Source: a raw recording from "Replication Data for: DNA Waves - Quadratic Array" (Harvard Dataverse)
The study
Cell-free polymer physics. Solutions of purified, fluorescently stained DNA are driven by pressure through a microfluidic channel holding a square array of fixed micropillars and filmed. DNA length (1 to about 166 kbp), concentration, buffer and pressure vary between recordings. Nothing is alive or enzymatically active.

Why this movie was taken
It is one of many recordings; neighbouring files use the same DNA and buffer at 500 to 2000 mbar. Here phage lambda DNA (48.5 kbp) is at a nominal 3000 mbar, mid-array (inferred from the file name). Single panel, widefield fluorescence, 10x. Grey is DNA-bound dye (YOYO-1 per the paper); brightness roughly follows local DNA amount and illumination. Pillars (pitch about 18 µm) and walls are dark. About 1.60 µm/pixel (inferred). 225 consecutive raw frames, 21.0 ms apart, 19 ms exposure, 7.62 to 12.34 s of a 20 s recording. One fixed contrast, gamma 0.8; brightness cannot be compared between movies. Single molecules are not resolved. Flow direction and pressure switching times are not recorded; fluid may pass several pillars between frames. The excerpt was not chosen for its content and may be uneventful.

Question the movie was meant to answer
How is the DNA distributed among the pillars at this pressure, and does that distribution change over time?

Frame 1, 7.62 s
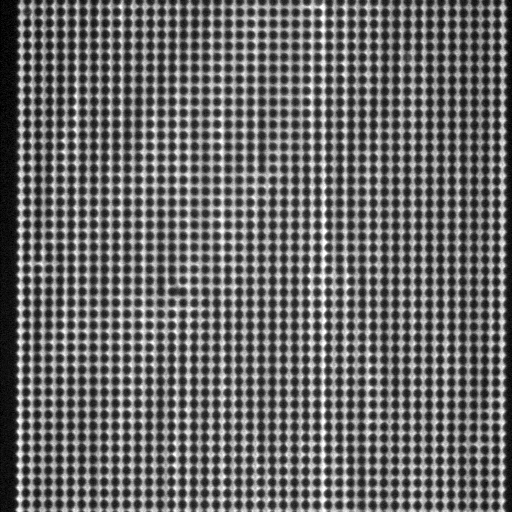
The system is a solution of phage lambda DNA pushed by pressure through a lattice of fixed pillars. Each 48.5 kbp molecule is a flexible coil about a micrometre across at rest, and stretched out it is roughly as long as the pillar pitch. In 0.1x TE, little salt screens the backbone charges, so the coils swell. In 5x TE, lambda DNA at 400 ng/µL is about four times its overlap concentration [PMC10893274], so at 50 ng/µL these swollen coils are probably close to overlapping rather than clearly beyond it. Such a solution is still elastic: flow through the gaps stretches the chains, and they recoil if given time. In square pillar arrays, strong flow of concentrated DNA gathers the molecules into waves [PMC10893274]. The recording asks whether that happens at nominally 3000 mbar.

At this moment DNA fills the spaces between pillars throughout the array, but unevenly. It is concentrated in lanes parallel to the side walls, including one nearly continuous lane right of centre and several shorter ones, which suggests transport along that axis, though one frame cannot show motion or its direction. The gaps linking neighbouring lanes are generally dimmer, except in a broad oblique zone that runs from near the left wall, past a dark bridge joining two pillars, toward the top centre. The bridge is probably a lattice defect or debris excluding DNA, and its place on the edge of this zone suggests it diverts fluid across the lanes. Whether lanes and zone are fixed by the device or shift with the polymer needs later frames.

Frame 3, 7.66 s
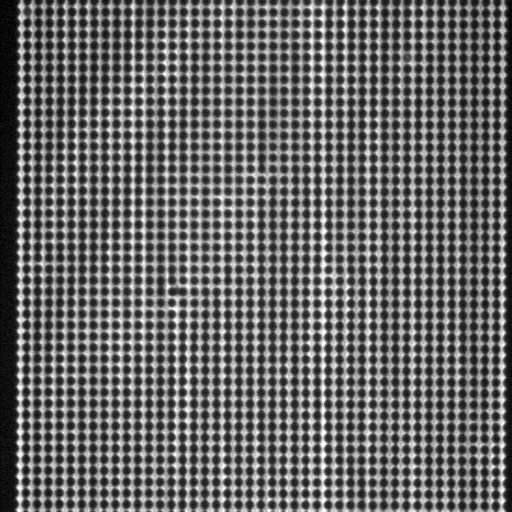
Flow is rearranging the DNA within tens of milliseconds, and on the bridge's side of the array the change has a shape: an oblique band of DNA-rich crosswise gaps advances between the bridge and the left wall. Its wall end trails and its end toward the centre leads, and it moves about three pillar rows per frame toward the top of the field, leaving DNA-poorer gaps behind it. The variations along the lanes shift the same way, so flow runs parallel to the side walls, and the bridge's downstream side faces the top of the field.

Diffusion would carry a lambda coil well under a micrometre in this time, so moving fluid must be delivering the DNA. The short lane between the centre and the bridge has faded, and a pair stands out just upstream of the bridge. The long lane right of centre keeps its place with a slightly smaller load, so persistent and transient lanes coexist. The fixed bridge, with DNA-filled crosswise gaps on its upstream, wall-side flank, supports a defect or lodged debris that forces fluid sideways. The band may be a local change of flow state caused by elastic stress in stretched chains, but stress itself is not reported here, and two frame steps cannot separate it from carried patches of solution.

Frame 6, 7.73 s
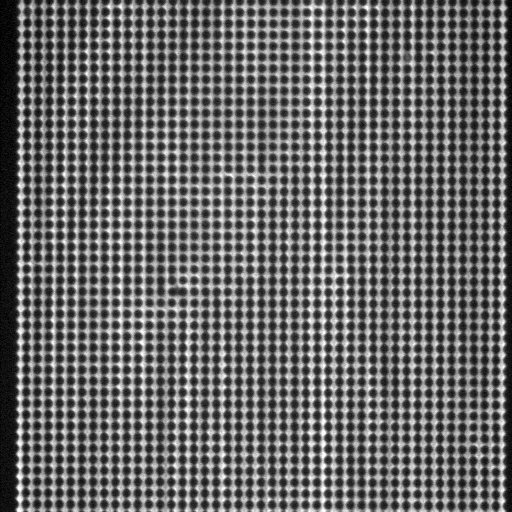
The flow keeps reshuffling DNA on the bridge's wall side as the first oblique band leaves downstream and weaker ones follow it from near the bridge. Crosswise gaps there fill and empty as these bands pass, so fluid is crossing between lanes in an organised front rather than at random gaps.

The long lane right of centre persists with modest changes in load. Upstream of the bridge, the lane directly in line with it has lost much of its DNA, and its neighbour remains concentrated for part of its length. The crosswise gaps on the bridge's upstream, wall-side flank stay DNA-filled, which fits fluid being turned aside before the blocked gap.

Farther in, between the bridge and the long lane, a short stretch between pillars stays DNA-poor, and at its upstream end DNA sits in crosswise gaps, including a bright oblique streak. With flow toward the top of the field, this looks like a second partial blockage with a depleted wake behind it. Both obstacles lie on the edge of the broad oblique zone of filled crosswise gaps.

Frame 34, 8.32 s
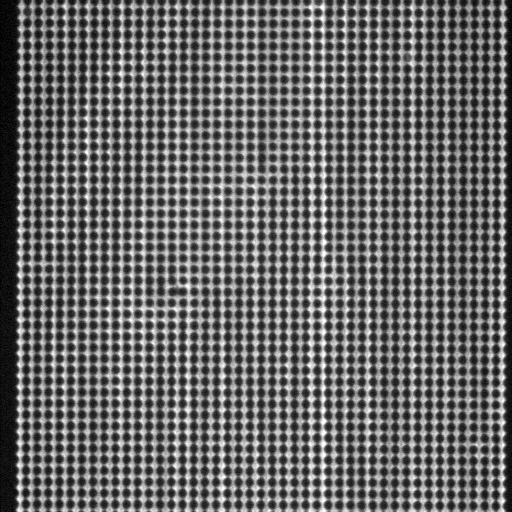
Two kinds of motion now separate. Toward the far wall and in the long lane, DNA-rich stretches are carried downstream at roughly 20 pillar rows per frame, about 17 mm/s. Between the bridge and the left wall, oblique bands of DNA-rich crosswise gaps advance only about three rows per frame, roughly 2.5 mm/s. One strong band crosses this region from 8.23 to 8.32 s, and weaker ones do so around 7.85 and 8.1 s.

A patch of solution simply carried by the stream would travel at the stream's speed, so the slow bands are more likely a travelling change in how fluid is routed between lanes. Elastic stress building and relaxing in stretched chains is the probable driver, though it is not reported here. The faster variation in the lanes is mostly uneven DNA supply being carried past. Because DNA passes about 18 pillars during each exposure, a short lane cannot be a frozen lump of moving DNA.

The long lane, the DNA-filled crosswise gaps beside the bridge, and the DNA-poor strip with filled gaps at its upstream end hold their places, so the device probably anchors them through defects or trapped debris.

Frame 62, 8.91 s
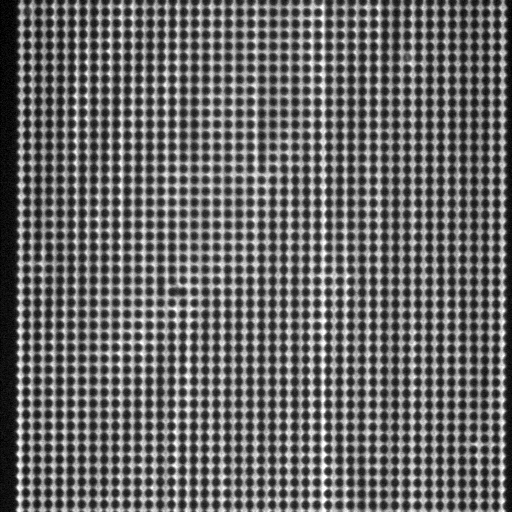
The slow oblique bands are at their weakest of the recording so far, while the anchored features hold. Between the left wall and the bridge, short lanes gain and lose DNA, and a modest band crosses from about 8.80 to 8.86 s. By the end two lanes stand out there, and another front is already rising from the upstream side. Banding is therefore intermittent, as expected if stress must build before the flow changes its route.

The crosswise gaps on the bridge's upstream, wall-side flank stay DNA-rich. The bridge probably fixes where fluid is diverted, while the state of the passing solution varies how much.

The long lane right of centre persists, but its neighbour has weakened along much of its length, so the location is stable and the DNA load is not. On that side the variations still travel downstream at about the stream's speed, which fits uneven DNA supply being carried along a fixed path.

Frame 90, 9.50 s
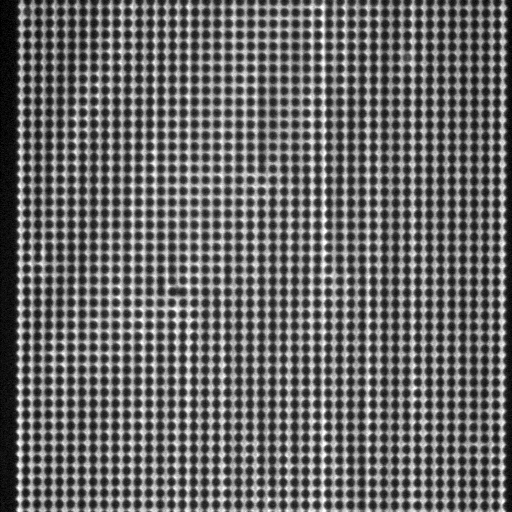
Oblique bands strengthen and sweep the wall side of the bridge repeatedly. One crosses from 8.93 to 9.05 s, a second from 9.20 to 9.28 s, and two more follow by 9.50 s. Each is a slanting row of DNA-filled crosswise gaps roughly ten columns long, with depleted gaps beside it, and each advances about three pillar rows per frame downstream and toward the wall. The brief lanes here are largely the footprints of these bands: the pair that stood out at 8.91 s is replaced as the first one passes.

DNA in the lanes toward the far wall travels about seven times faster, so the bands move through the fluid rather than with it. In other work on square arrays, DNA waves are zones of higher concentration and chain extension with a shared orientation [PMC10893274]. These bands may be a local, short-lived form of the same behaviour, though chain extension is not measured here.

The bridge's wall-side crosswise gaps and the DNA-poor strip nearer the centre persist, supporting fixed obstacles as anchors. The long lane also remains, with its upstream part weaker by the end.

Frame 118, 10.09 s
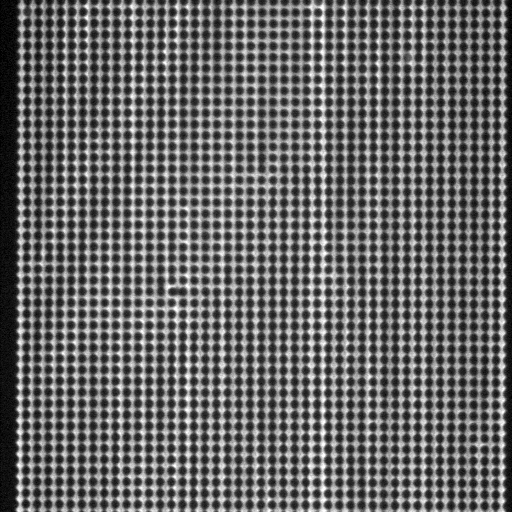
Oblique DNA bands keep crossing the wall side of the bridge, notably at 9.68 to 9.79 s and 9.90 to 10.00 s. Before the second, a lane one column wall-side of the bridge is DNA-rich at 9.79 and 9.90 s, joined by another nearer the wall. By 9.98 s the band has turned that lane pattern into short segments stepped obliquely across several columns, so the steps are the band itself, caught partway downstream. A fainter band with the same slant appears at the same time beyond the long lane, toward the far wall.

Fluid in these bands passes sideways as well as along the lanes. Their slow advance, about three pillar rows per frame against roughly twenty for DNA in the lanes, argues against patches simply carried by the flow and fits a travelling flow state. Stretched chains probably sustain it, though nothing here reports stress.

The bridge's wall-side crosswise gaps stay filled with only small changes, so diversion there is steady. The long lane's neighbour brightens, fades and recovers along its length, supporting a fixed path with a variable DNA supply. The DNA-poor strip nearer the centre persists.

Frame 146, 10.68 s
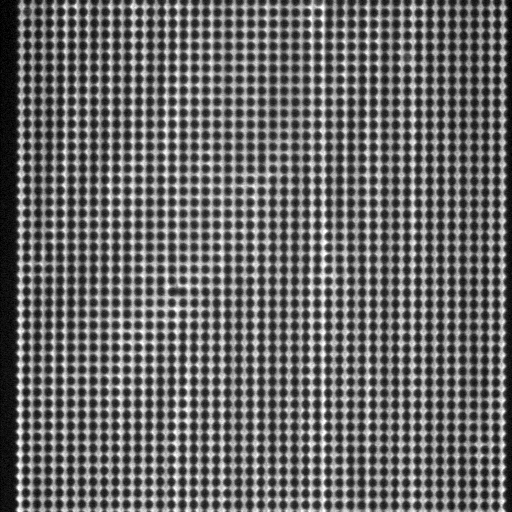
The wall side goes through two more oblique bands, at about 10.17 to 10.30 s and 10.51 to 10.61 s, with a third entering by the end. Around them the lanes change as before: depleted columns at 10.19 s give way to concentrated lanes at 10.38 s, which are gone about 0.1 s later. The bands recur irregularly, so the region keeps returning to a similar state without settling, as in a self-sustained instability.

The long lane right of centre and its neighbour fade along part of their downstream half after 10.49 s, while the upstream part stays DNA-rich. A lane between them and the far wall is more enriched by 10.68 s. On this side changes travel at about the stream's speed, so they probably reflect DNA supply more than switching.

The bridge's wall-side crosswise gaps remain filled throughout, consistent with a fixed obstacle steadily diverting fluid. The DNA-poor strip nearer the centre also holds.

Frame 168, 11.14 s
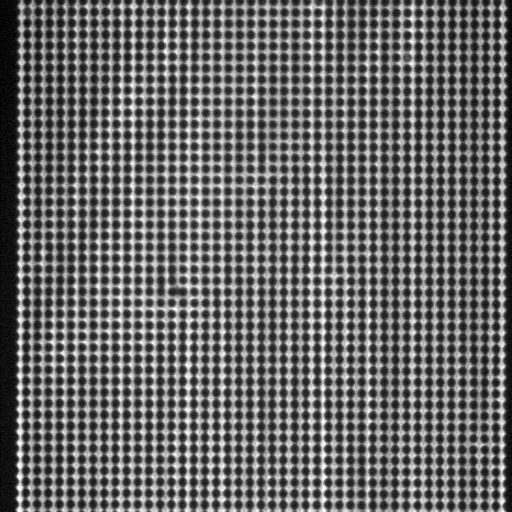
Oblique bands continue on both sides of the long lane. A strong one crosses the bridge's wall side at 10.84 to 10.93 s, and another is partway through at 11.14 s, when its DNA again lies in short segments offset from column to column. At the same time a band with the same slant sits near the downstream edge beyond the long lane, so the instability is strongest beside the bridge but not confined there.

The long lane's downstream half is DNA-rich at 10.99 s, then falls through 11.05 s to a low at 11.14 s, while its upstream half stays loaded. Its path is therefore stable while its supply fluctuates on a tenth-of-a-second scale.

Crosswise gaps on the bridge's upstream, wall-side flank stay DNA-rich. A short gap directly on its downstream side is DNA-poor at 11.14 s, as expected for a sheltered wake behind a blocked gap. Within the DNA-poor strip nearer the centre, one gap has slowly gained DNA since about 10.6 s, which may be molecules catching on an obstacle.

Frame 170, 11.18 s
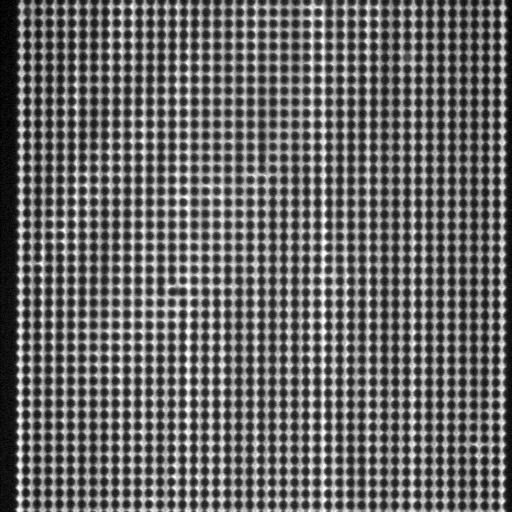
Flow replaces much of the local DNA arrangement within two frames (42 ms). The long lane's downstream half, weak at 11.14 s, is DNA-rich at 11.16 s and near its usual load at 11.18 s. At about 17 mm/s the stream covers some 20 pillar rows per frame, enough to refill that length. Recoil is probably slower: the relaxation time measured for lambda DNA at 400 ng/µL was 1.43 s [PMC10893274], and although it should be shorter here, refilling by incoming DNA is the simpler explanation.

On the bridge's wall side the band caught at 11.14 s moves on downstream and the next one follows, advancing three to four rows per frame. DNA therefore changes columns there without any lane being emptied by the main stream.

The DNA-poor gap on the bridge's downstream side has filled by 11.16 s, so its shelter is only intermittent. The DNA-poor strip and a small DNA-rich crosswise patch near the far wall hold their places, probably at fixed defects.

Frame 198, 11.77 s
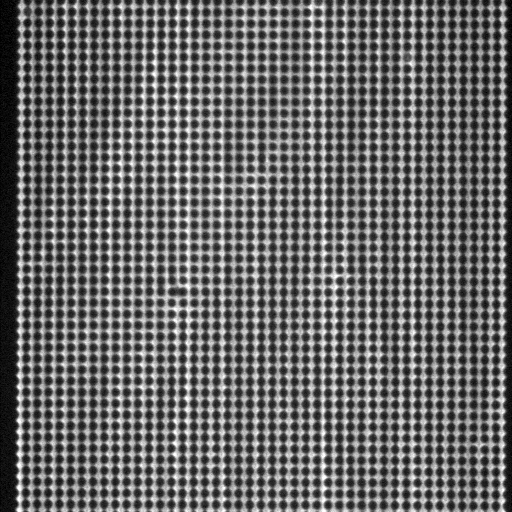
Oblique bands keep sweeping the wall side: one leaves by about 11.22 s, weaker ones pass around 11.4 s, a strong one crosses from 11.58 to 11.71 s, and another is under way by 11.77 s. Between bands DNA runs more along the columns. A lane about two columns centre-side of the bridge is loaded at 11.67 s, and by 11.77 s lanes in line with the bridge and about two columns wall-side of it stand out.

By 11.77 s the long lane has lost DNA along most of its length, most plainly in its middle, while a crosswise patch beside it is filled. Some fluid probably sidesteps there, but a leaner stretch of incoming solution would also dim the lane.

The bridge's wall-side crosswise gaps, DNA-rich through 11.67 s, weaken by 11.77 s, so the diversion varies. In the DNA-poor strip, one gap now holds a compact DNA-rich speck that has brightened gradually, which suggests DNA or debris accumulating at an obstacle there.

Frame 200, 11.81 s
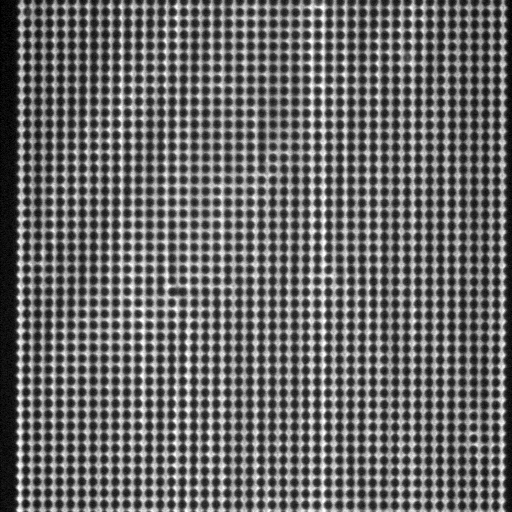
The long lane recovers within 42 ms. Its middle reloads by 11.79 s while its downstream part is weak, and by 11.81 s it is DNA-rich along nearly its whole length. That order, upstream before downstream, fits refilling by the incoming stream. The sidestep or lean patch at 11.77 s was therefore brief, and the path is a recurrent default.

On the bridge's wall side the oblique band moves on, two to three pillar rows per frame, and by 11.81 s a lane about five columns from the bridge is strongly loaded in its wake. A second slanting band appears near the downstream edge beyond the long lane. The bridge's wall-side crosswise gaps are enriched again, so the diversion has also recovered. The slow advance of the band beside such a fast stream again points to a travelling flow state rather than carried patches, with elastic stress its probable but unmeasured driver. The DNA-poor strip persists, with its bright speck in place.

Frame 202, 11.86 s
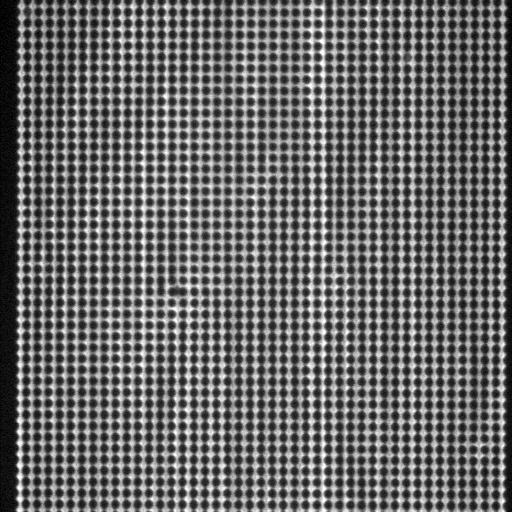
One oblique band leaves the wall side and the next takes its place within 42 ms, which explains the turnover of lanes there. The lane about five columns wall-side of the bridge, strongly loaded at 11.81 s, has broken up by 11.83 s, when the new band fills crosswise gaps across the columns just downstream of the bridge. By 11.86 s that band has moved about three rows on, and lanes stand out in other columns, including one about three columns wall-side of the bridge. The spread-out appearance between two sets of lanes is the passage of a DNA-filled front, not a uniform mixing of the region.

The long lane stays DNA-rich along nearly its whole length, supporting it as the default path, while its neighbour weakens at 11.83 s and reloads by 11.86 s. The gap on the bridge's downstream side is DNA-poor again, so that pocket is recurrent, probably sheltered intermittently by the obstacle. The DNA-poor strip persists.

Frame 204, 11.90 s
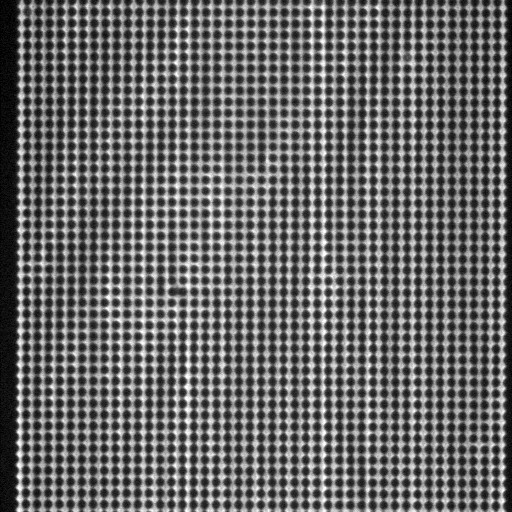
The wall side repeats the sequence: the oblique band formed near 11.83 s travels on toward the wall and downstream, about three pillar rows per frame, and by 11.90 s another is filling crosswise gaps beside the bridge. Two parallel bands are then present at once, separated by DNA-poor gaps, the clearest sign yet that they form a short wave train. As they pass, the lanes they cross lose contrast and others stand out between the bridge and the DNA-poor strip and upstream of the bridge.

Successive bands are roughly 14 rows apart, about a quarter of a millimetre, so one passes a given pillar about every tenth of a second while the train lasts. Such a train fits an instability that reloads at the obstacle and is shed downstream, probably as chains stretch and relax.

The gap on the bridge's downstream side refills. The long lane stays loaded upstream, while its downstream part dips at 11.88 s and partly recovers by 11.90 s.

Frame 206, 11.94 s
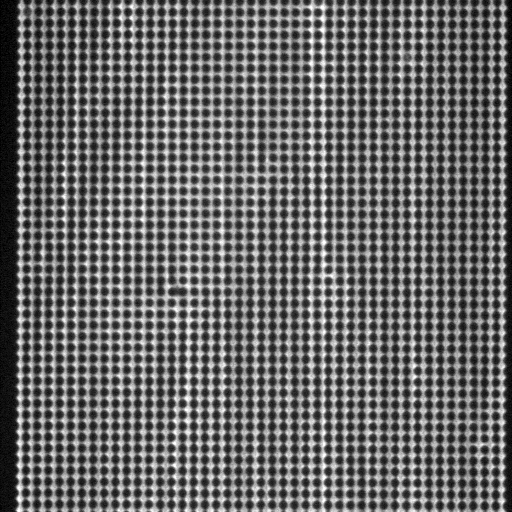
The leading oblique band fades near the downstream edge while the one behind it spreads across the wall side, moving about three pillar rows per frame. Lanes change with it: at 11.92 s DNA favours short stretches in line with the bridge, and by 11.94 s a lane about five columns in from the left wall and one about four columns centre-side of the bridge are loaded, the second where DNA was enriched at 11.90 s. A path can thus reload quickly, though a single repeat is weak evidence of memory in the flow.

The long lane's downstream part and its neighbour fade at 11.92 s and recover by 11.94 s, when its upstream part has become leaner instead. A dip that appears upstream after the downstream part has recovered is what a new lean stretch entering from upstream would produce, so supply rather than switching probably governs this lane. The DNA-poor strip and its bright speck hold.

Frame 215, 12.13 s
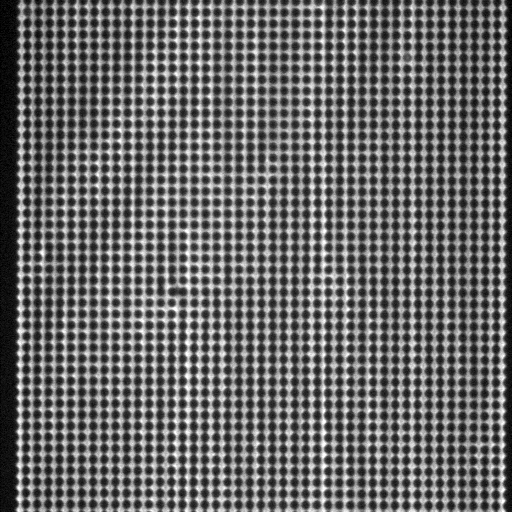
The wave train on the wall side builds to its strongest band of the recording. One band passes out by about 12.02 s, another approaches from upstream of the bridge, and from 12.07 s a third forms just downstream of the bridge. By 12.13 s it runs obliquely from near the left wall toward the centre as a nearly straight line of filled crosswise gaps, still advancing about three pillar rows per frame. The short DNA-rich segments stepping toward the wall are this band.

A pair of lanes about five columns wall-side of the bridge is loaded at 11.96 s and lost by 12.00 s, and at 12.04 s DNA favours lanes close to the bridge's column, so the lanes turn over as the bands pass. The starting place, just behind the obstacle, suggests that the blocked gap triggers each front, probably by loading stress in chains forced around it.

Upstream of the bridge the adjoining lanes and the wall-side crosswise gaps are well filled at 12.13 s. The long lane is leaner along its length then, and its downstream neighbour, DNA-rich at 12.07 s, has weakened.

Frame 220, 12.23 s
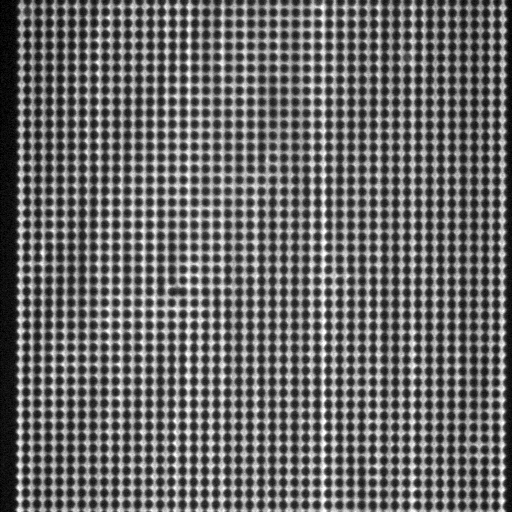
The strongest oblique band sweeps out of the wall side by 12.19 s, leaving depleted gaps in its wake, and for a few frames no band of comparable strength replaces it. Crosswise gaps just downstream of the bridge fill diffusely instead. The wave train therefore starts and stops, which fits an instability close to its threshold or one interrupted by changes in the incoming DNA.

With the band gone, DNA runs more along the columns. By 12.23 s it favours lanes on the downstream side of the array, one close to the bridge's column and another about seven columns wall-side. Dim crosswise gaps near the wall and better-linked columns toward the centre remain distinct, so the broad oblique zone of diverted fluid outlasts individual bands.

The long lane right of centre becomes DNA-rich along nearly its whole length by 12.21 s and stays loaded upstream at 12.23 s, standing out more from its neighbour. Reloading this fast again points to incoming DNA. The DNA-poor strip persists, with the speck in it.

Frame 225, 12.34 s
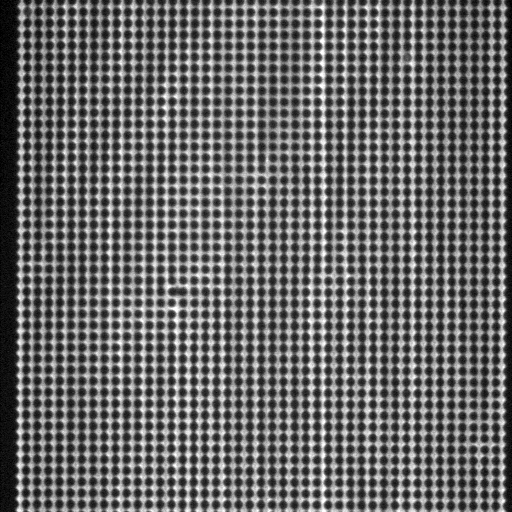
The recording ends in a quieter phase: only narrow, weaker oblique bands cross the wall side, still moving about three pillar rows per frame. Lanes change more gently with them. A short lane between the bridge and the DNA-poor strip is loaded at 12.26 s, then gone, and at 12.32 s the offset segments are again a slanting band. Upstream of the bridge, lanes that were weak at 12.23 s are loaded by 12.34 s. The long lane right of centre is DNA-rich, especially downstream.

Behind this turnover the average pattern has drifted slowly. Since the start, columns in line with the bridge and up to three on either side have gained DNA, while the long lane and its neighbour have lost a little. The change runs the whole length of the columns, from the upstream edge onward, so it was probably set by the solution arriving rather than made in view.

At this pressure, then, DNA lies in lanes fed by a fast stream, crossed beside the bridge by slow oblique bands. The slow bands cannot be explained as patches moving with the stream; elastic stress is their probable, unmeasured driver.

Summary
Pressure drives lambda DNA, probably close to overlap, through fixed pillars. The gaps stretch the chains, which can store elastic stress. DNA filled the array throughout, in lanes parallel to the side walls. Flow ran toward the top of the field. DNA-rich stretches in the long lane and toward the far wall were carried about 20 pillar rows per frame, roughly 17 mm/s.

Between the bridge and the nearer wall, mostly downstream of the bridge, oblique bands of DNA-filled crosswise gaps swept past again and again (for example 8.23 to 8.32, 8.93 to 9.05, 9.20 to 9.28 and 12.07 to 12.19 s). They advanced only about 3 rows per frame, roughly 2.5 mm/s, so they were not patches carried by the stream. The brief lanes and obliquely stepped segments there (9.98, 11.14 and 12.13 s) were largely these bands. Fainter ones crossed beyond the long lane.

Other features stayed in place: the long lane, a broad oblique zone of filled crosswise gaps along the bridge, and a DNA-poor strip nearer the centre, where one gap slowly gained a bright speck. The average also drifted: columns near the bridge's own gained DNA, and the long lane and its neighbour lost a little.

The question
Largely answered. DNA was distributed in lanes with a fixed oblique zone of crosswise links, and it changed on three scales: carried variation within a frame or two, bands lasting about 0.1 s, and a slow drift over 4.7 s. The bands were local and intermittent, not the regular device-wide waves reported for more concentrated DNA in square arrays [PMC10893274].

The movie does not establish the cause. Elastic instability is likely for the slow bands, and uneven supply for much of the fast lane variation, but stress and chain extension are not reported. In the same field at 500 mbar the obstacles, the long lane and part of the filled zone are present, but the slow travelling bands are not found. A stretch at 2000 mbar, elsewhere, shows one slanting, slow-moving pattern, so the threshold lies below 3000 mbar or depends on place.

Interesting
1. Turnover was strongest just downstream of the bridge on its wall side. A blocked gap may seed local waves. The association is clear; cause is uncertain. Test: build arrays with and without one blocked gap, reverse the flow, and compare DNA with a dyed Newtonian fluid.

2. The long lane kept its path while its DNA load rose and fell at the stream's speed, and it is also there at 500 mbar. It is probably a DNA-rich stream set upstream; similar stripes in other devices were attributed to sample variation and focusing in the inlet [PMC10893274]. Confidence is moderate. Test: image from the inlet while tracking beads, to separate fluid speed from DNA amount.

3. The bands crept about seven times slower than the DNA beside them. If elastic, their speed and spacing (about a quarter of a millimetre) should change with relaxation time. Confidence in the two speeds is high, in the mechanism moderate to low. Test: strobed, faster imaging with polarization to read chain stretch, varying DNA length and viscosity.

